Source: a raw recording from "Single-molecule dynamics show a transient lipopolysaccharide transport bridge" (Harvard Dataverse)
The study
The authors film single dye-labelled subunits (LptA, B, C, D or E) of the machine that carries lipopolysaccharide from the inner to the outer membrane of bacteria (inferred to be live Escherichia coli), to follow spot movement and lifetimes.

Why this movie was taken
It is one of several recordings of labelled LptB, the cytoplasmic ATPase of the inner-membrane complex, in cells carrying an arabinose-inducible LptC-LptA fusion. This is the control without arabinose; matching movies are induced. The subunit is inferred from strain numbers; tag and dye are unknown. Grey: LptB fluorescence, single-molecule TIRF, lighting only the cell side next to the coverslip. Cell outlines are not shown. No stimulus during filming. 150 frames, 0.50 s apart, 0 to 74.8 s, the start of a 200 s recording. Spot-rich 30.7 µm square crop, enlarged 2x, 0.080 µm per pixel; lightly smoothed, static background subtracted, fixed contrast with the brightest objects saturated; no bleach or drift correction. Spots are diffraction-limited, may vanish by bleaching, blinking or leaving the lit zone, and some may be dye on the glass. Brightness and spot counts cannot be compared between movies.

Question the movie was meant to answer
How do labelled LptB spots behave, and how long do they last, when the fusion is not induced?

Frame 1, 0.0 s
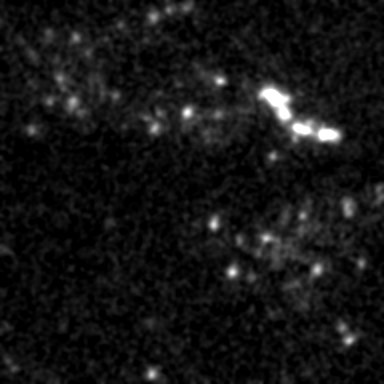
LptB is the ATPase that powers lipopolysaccharide (LPS) export. From other work, two LptB subunits sit on the cytoplasmic face of the inner membrane, bound to LptF and LptG, and ATP binding and hydrolysis drive LPS out of the membrane onto LptC. LptA then carries it across the periplasm to LptD and LptE in the outer membrane. A complex joined to that nearly immobile outer-membrane partner should be held in place, whereas an unbridged one should diffuse within the inner membrane. LptB movement and spot lifetime can therefore hint at how long bridges last, although bleaching also ends spots. Here the LptC-LptA fusion is not induced, giving the baseline for the induced cells.

At the start, labelled LptB is already present as separate, diffraction-limited spots, gathered in loose groups that probably mark cells. Sharp spots could be tethered complexes or dye on the glass; the fainter haze among them may be LptB moving fast enough to blur, or out-of-focus signal. The saturated chain, roughly 8 µm long, is too bright and extended to be single molecules; it may be heavily labelled or damaged cells, or aggregated dye. One frame cannot distinguish held from mobile LptB.

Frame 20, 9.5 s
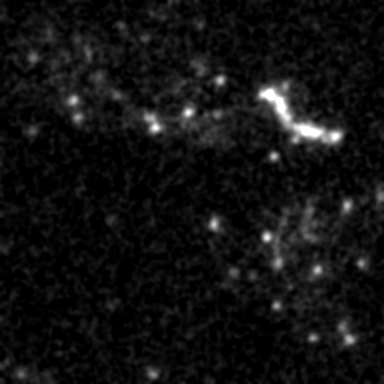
LptB now separates into held and mobile populations. More than a dozen spots stay within about 0.2 µm of their starting places for 9.5 s, although a freely diffusing membrane complex would probably wander much farther; inner-membrane proteins generally diffuse throughout the cell (PMC5852019). They fit LptB locked into bridges made with the cell's own LptC and LptA, though dye on the glass would look equally still. Between them, fainter LptB signal changes from frame to frame but, over the whole interval, fills straight rods slightly under 1 µm wide and about 3 µm long, the size of E. coli cells. Each patch is therefore a cluster of cells, with unbridged complexes diffusing along their inner membranes.

Held spots also turn over: a group of three disappears one by one, by release or bleaching, while several new spots appear, including one beside a persistent spot in a dense patch. These may be mobile LptB being captured, or blinking dye. The general softening at 3.0 s is a brief focus loss.

Bright regions shift along the saturated chain while its outline holds, so crowded, mobile label in joined cells now seems likelier than a rigid dye aggregate.

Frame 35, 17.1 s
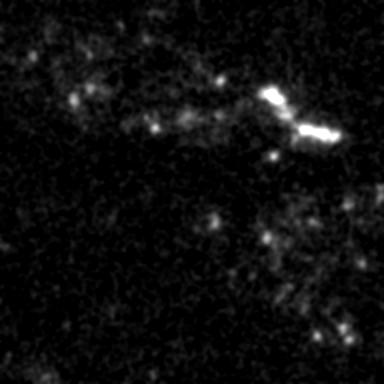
LptB continues to exchange between held and mobile states, and one release can be followed. Left of the chain, a bright spot held since the start weakens after 16.1 s and by 17.1 s gives way to a broad haze centred a few tenths of a micrometre along the same band. Most of the light in that small area remains through the change, so a bridge opening and LptB starting to move fits better than bleaching, which would have removed it.

About ten other spots stay in place throughout these 7.6 s, while others are lost one by one: one in the lower dense patch by 11.0 s, another between 12.0 and 13.1 s. Those losses could be release or bleaching.

Near the lower pair, a spot missing from 11.0 to 14.6 s returns by 16.1 s within about 0.3 µm. Either the dye blinked or the site captured another complex, so not every disappearance marks release. Steady spots outside the haze, such as the one just below the chain, are weaker evidence for bridges because they may be dye on glass.

Signal in the chain keeps redistributing, now with a narrow, dim junction that supports joined cells.

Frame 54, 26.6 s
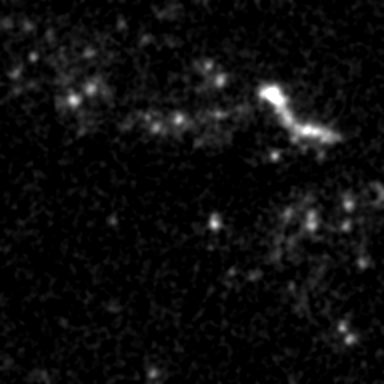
LptB keeps being held at discrete sites for different lengths of time, and it can move from one hold to the next. The haze left by the spot that ended left of the chain sharpens by 17.6 s into a new spot about 0.8 µm away in the same band, with most of the light there retained. This is best read as one LptB released, mobile for about a second, then held at a different site, though a swap between two molecules cannot be excluded. The new site is occupied until about 21 s, empty until about 25 s, then lit again from 25.6 s, so recapture at a favoured site or blinking is possible too.

Other holds start and stop. In the lower dense patch a spot appears by 18.1-18.6 s, stays within about 0.2 µm and is gone by 26.1-26.6 s, a hold of about 7.5 s that release or bleaching could have ended. In the left group a bright spot appears at about 17.5 s beside a persistent one and remains. About ten other spots outlast the interval; the lone member of the lower trio disappears by 18.6 s.

In the chain, the outer end of the right-hand segment dims sharply between about 18 and 20 s, while the junction fluctuates. Label may be redistributing or bleaching, or that end lifting from the glass; saturation could hide similar loss in the other segment.

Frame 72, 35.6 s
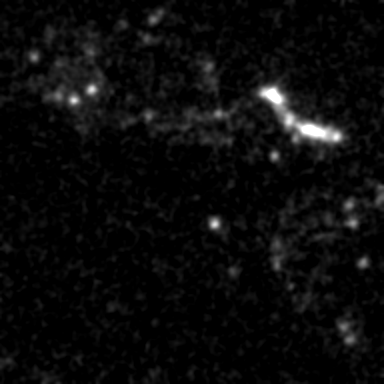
Held LptB is lost somewhat faster than it is replaced over these 9 s, while the mobile pool remains visible. The middle patch loses one spot by 28.1 s, and the site that had been reoccupied left of the chain empties between 30.1 and 30.6 s, leaving mainly haze. Above it, a spot occupied since the start ends in a single step at about 33 s, as expected for one molecule released or bleached. At one site in the lower dense patch LptB lights up repeatedly, last at 30.1 s, so brief recapture or blinking continues there.

Capture has not stopped: a bright spot settles beside the long-lived one at the right of the lower patch at about 34.5 s, and another starts near the top at about 34 s; both remain. The excess of losses could be bridges opening without equally frequent recapture, but cumulative bleaching would produce it too. In the lower patch, the fainter signal keeps filling the same rod-shaped cells, brighter here and there from frame to frame, as mobile LptB in the membrane would.

About eight spots persist, including the bright upper-left pair. These could be long-lived bridges, although the isolated spots could still be dye on glass.

The chain's outer end re-brightens at 28.1 s, dims, then recovers by 34.1 s, so its earlier dimming was not simply bleaching. A focus also forms at the junction by 31.1 s and weakens by 35.6 s, favouring redistributing label or small changes in contact with the lit zone.

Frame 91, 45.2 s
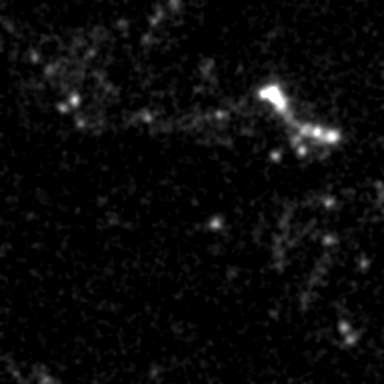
LptB is still captured at new sites while older holds end. One member of the upper-left pair is gone by 37.1 s after a hold of about 19 s. Its partner stays, and new spots form beside it, one brief at 37-38 s, one flickering from about 37 s, and one settling from about 44 s. Below the chain, haze sharpens into a spot by 42.2 s that holds through 45.2 s, as expected if mobile LptB were captured by a bridge.

In the lower dense patch, two spots flash up at 42.2 s and vanish by 43.7 s; one site lights again by 44.7 s, which blinking or recapture could explain. The right-hand pair beside them, about 1.5 µm apart, lasts through 43.7 s, then both spots disappear together by 44.2 s while spots elsewhere stay sharp. Two independent releases in the same half second would be a coincidence, so that stretch of membrane leaving the lit zone is at least as likely.

The chain's right segment thins into separate foci while the left stays saturated, through bleaching, redistribution or lost contact. The isolated spots and lower-right pair persist.

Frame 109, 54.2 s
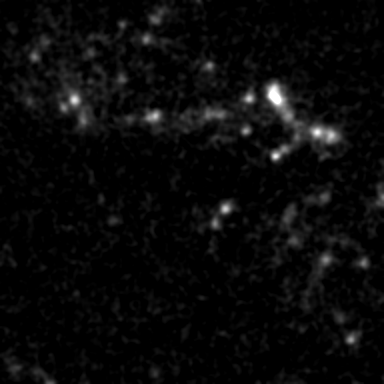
LptB is still being captured at new sites, and some of those holds now last several seconds. Beside the chain's upper segment, a spot appears at about 46 s and stays put through 54.2 s; a dimmer one below it appears within the same half second and also stays. Both arise where haze lay nearby, fitting mobile LptB joining bridges, though their joint arrival could also be membrane coming into the lit zone. A third, dimmer hold begins in the upper-left region at about 46.5 s. In the lower dense patch, a spot held since 45.2 s ends at about 54 s, a hold of about 8.5 s, and the focus that sharpened below the chain is lost by 46.7 s, after about 4 s; either could be release or bleaching.

The isolated central spot, already dimmer since about 46 s, gains a brighter neighbour about 1.4 µm away at 51.2 s, which dims at 52.7 s and recovers. With no mobile pool visible around it, blinking dye or label landing on the glass is at least as likely as capture. The upper member of the lower-right pair, long persistent, disappears between 52.7 and 54.2 s.

The chain's upper lobe narrows by 53-54 s. At 54.2 s a faint arm of signal links the junction to the steady spot below the chain, which suggests that this spot may lie at the end of a cell rather than on bare glass.

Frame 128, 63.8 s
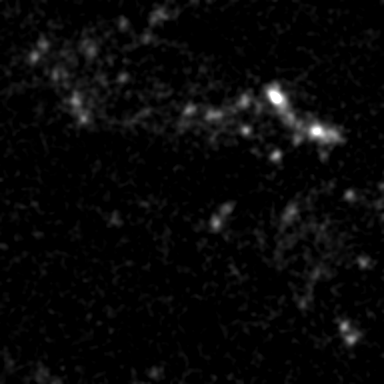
LptB keeps turning over while some holds prove long. The spot beside the chain's upper segment stays put through 62.8 s, about 17 s after it appeared, then is lost within half a second; a blurred signal at 63.8 s lies about 0.5 µm from it, so LptB may have been released nearby. The dimmer one below it is still there. Bridges lasting that long are plausible, although bleaching could have ended the first hold. At the edge of the lower dense patch, a new spot appears by 57.2 s and remains for at least 6.5 s, probably captured LptB.

Other sites hold briefly: one in the hazy band left of the chain sharpens by 58-59 s and blurs by 60.7 s, fitting release into the mobile pool or blinking. A dim spot in the upper-left region, held for about 42 s, also ends at about 62 s. The arm and foci linking the chain to the spot below it vanish between 57.2 and 59.7 s, leaving that spot.

The upper member of the lower-right pair is distinct again by 57.2 s, so its earlier loss was not lasting and may have been blinking, recapture or a new molecule nearby. The central spot's neighbour also fades by 59.2 s, then partly recovers, another warning that disappearance need not mean bridge breakage.

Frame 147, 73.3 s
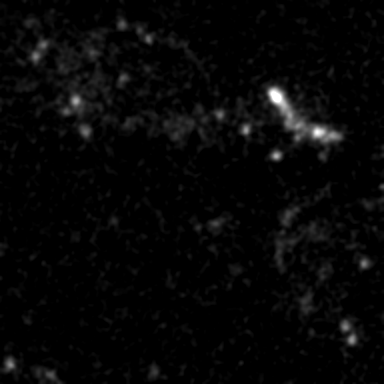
LptB keeps moving between held and mobile states, and both short and long holds end or begin here. In the left group, one spot persists while its partner is lost by 68.3 s. Another appears beside the persistent spot by 68.3 s and a third, about 1 µm from the lost site, by 71.8 s, as expected if mobile LptB is captured at different bridges. In the lower dense patch, a spot holds only from about 65 to 68 s, then leaves haze. Near the lower-left corner, a new spot settles by 70.3 s and remains.

The spot that outlasted its neighbour beside the chain's upper segment is still held after about 28 s. In the central pair, the newer spot goes at about 67 s and the older one halves in a single step at about 69 s, leaving a faint spot that stays in place. Such a stepwise drop is what one of several dyes bleaching would give, and with no mobile pool around it, this object is probably label on the glass rather than a bridge.

So hold times range from a few seconds to tens of seconds without induction, but bleaching and blinking keep them from being read directly as bridge lifetimes.

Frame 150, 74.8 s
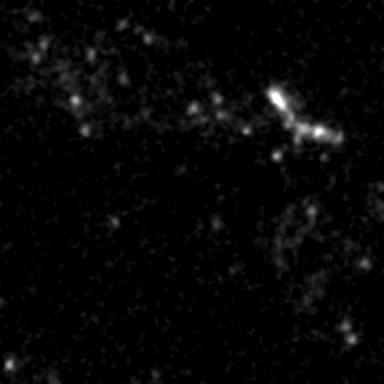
LptB in the mobile pool rearranges within half a second, while held LptB elsewhere stays put, so both states remain active without induction. In the band left of the chain, broad haze gives way to a spot by 74.3 s and a second, faint at first, that sharpens at 74.8 s, beside a held neighbour that barely moves. The first lies roughly 0.6 µm away by 74.8 s, so it may be LptB still diffusing or a different molecule. The second, like a focus in the lower dense patch, is sharp only in the last frame. Neither is yet evidence of bridge capture; mobile complexes can briefly slow or overlap.

The lower patch's haze changes in every frame but stays within the same rod-shaped cells, supporting diffusion along each cell's membrane. Beside the left group's persistent spot, the companion that appeared by 68.3 s is lost, through release or bleaching.

Spots beside and below the chain and the lower-right pair hold throughout. They could be longer-lived bridges, but dye on glass remains possible, and holds unfinished here have only minimum durations.

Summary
LptB is the ATPase of the LptB2FGC complex. From other work, it powers LPS extraction from the inner membrane, and an LptA bridge connects the complex to LptD and LptE in the outer membrane (PMC8727689). Inner-membrane proteins generally diffuse throughout the cell, but take on the restricted mobility of outer-membrane proteins when linked to them (PMC5852019). A bridged complex should therefore stay put, while an unbridged one should diffuse.

Both behaviours fit this movie. From 0 to 9.5 s more than a dozen LptB spots stay in place amid changing haze, which over time fills fixed, rod-shaped cells and is probably mobile LptB. Many held spots then end in one abrupt step, as single molecules should, while new ones begin: at about 17-20 s, near 34 s, at 42-47 s and at 57-72 s. Complete holds last from a few seconds to about 17, 19 and 42 s, and a few sites stay occupied in every frame from 0 to 74.8 s. Those persistent spots shift together by about 0.2 µm, probably stage drift. Mobile LptB still rearranges within half a second at the end. Overall, label dims, consistent with bleaching.

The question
Partly. Without induction, LptB spots exchange between held and apparently mobile states, and hold times vary widely. The 18.1-25.6 s frames show a hold of about 7.5 s in the lower patch. Beside the chain, two holds start at about 46 s: one ends after about 17 s, the other is unfinished after about 29 s. One spot in the left group and a dimmer one in the band left of the chain, both among cells, are seen from start to end, giving possible minimum holds near 75 s unless molecules were replaced unnoticed or the spots are dye on glass. The equally long-lived spot below the chain is a weaker case, because similar isolated spots lie well away from cells. Of 28 spots bright enough to time at the start, 14 are still lit at 20 s and 5 at the end. Bleaching, blinking (the lower-right pair, 53-57 s) and unfinished holds prevent a true bridge lifetime. Induced recordings show the same mix of mobile and held LptB, so the fusion's effect must be sought in bleach-corrected hold times, which this movie alone cannot give.

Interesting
1. One LptB appears to move between holds. Left of the chain a spot present from the start spreads into haze at 17.1 s, and by 17.6 s a spot stands about 0.8 µm away with most of the light retained, so bleaching is an unlikely cause. The new site empties after 21 s and is occupied again at 25.6-30.1 s. A bridge may break and LptB be recaptured at another outer-membrane LptD site, although two molecules could have swapped roles. Confidence is moderate. Faster imaging and two-colour imaging of LptB with LptD, plus blinking controls in fixed cells, would test it.

2. LptB haze in the lower patch, which looks like arcs in single frames, adds up to straight rods that keep their places from start to end. These are probably individual bacteria in a cluster, each filled by mobile LptB. Confidence is high; rods of the same kind appear in other recordings, induced and uninduced. Brightfield outlines would confirm it and show which held spots lie off cells.

3. The saturated chain thins and breaks into foci around a narrow junction. It may be joined cells with unusually abundant or clustered LptB, or dye that entered damaged cells. Confidence is low. A viability stain, unsaturated imaging and an untagged strain given the same dye would separate these.

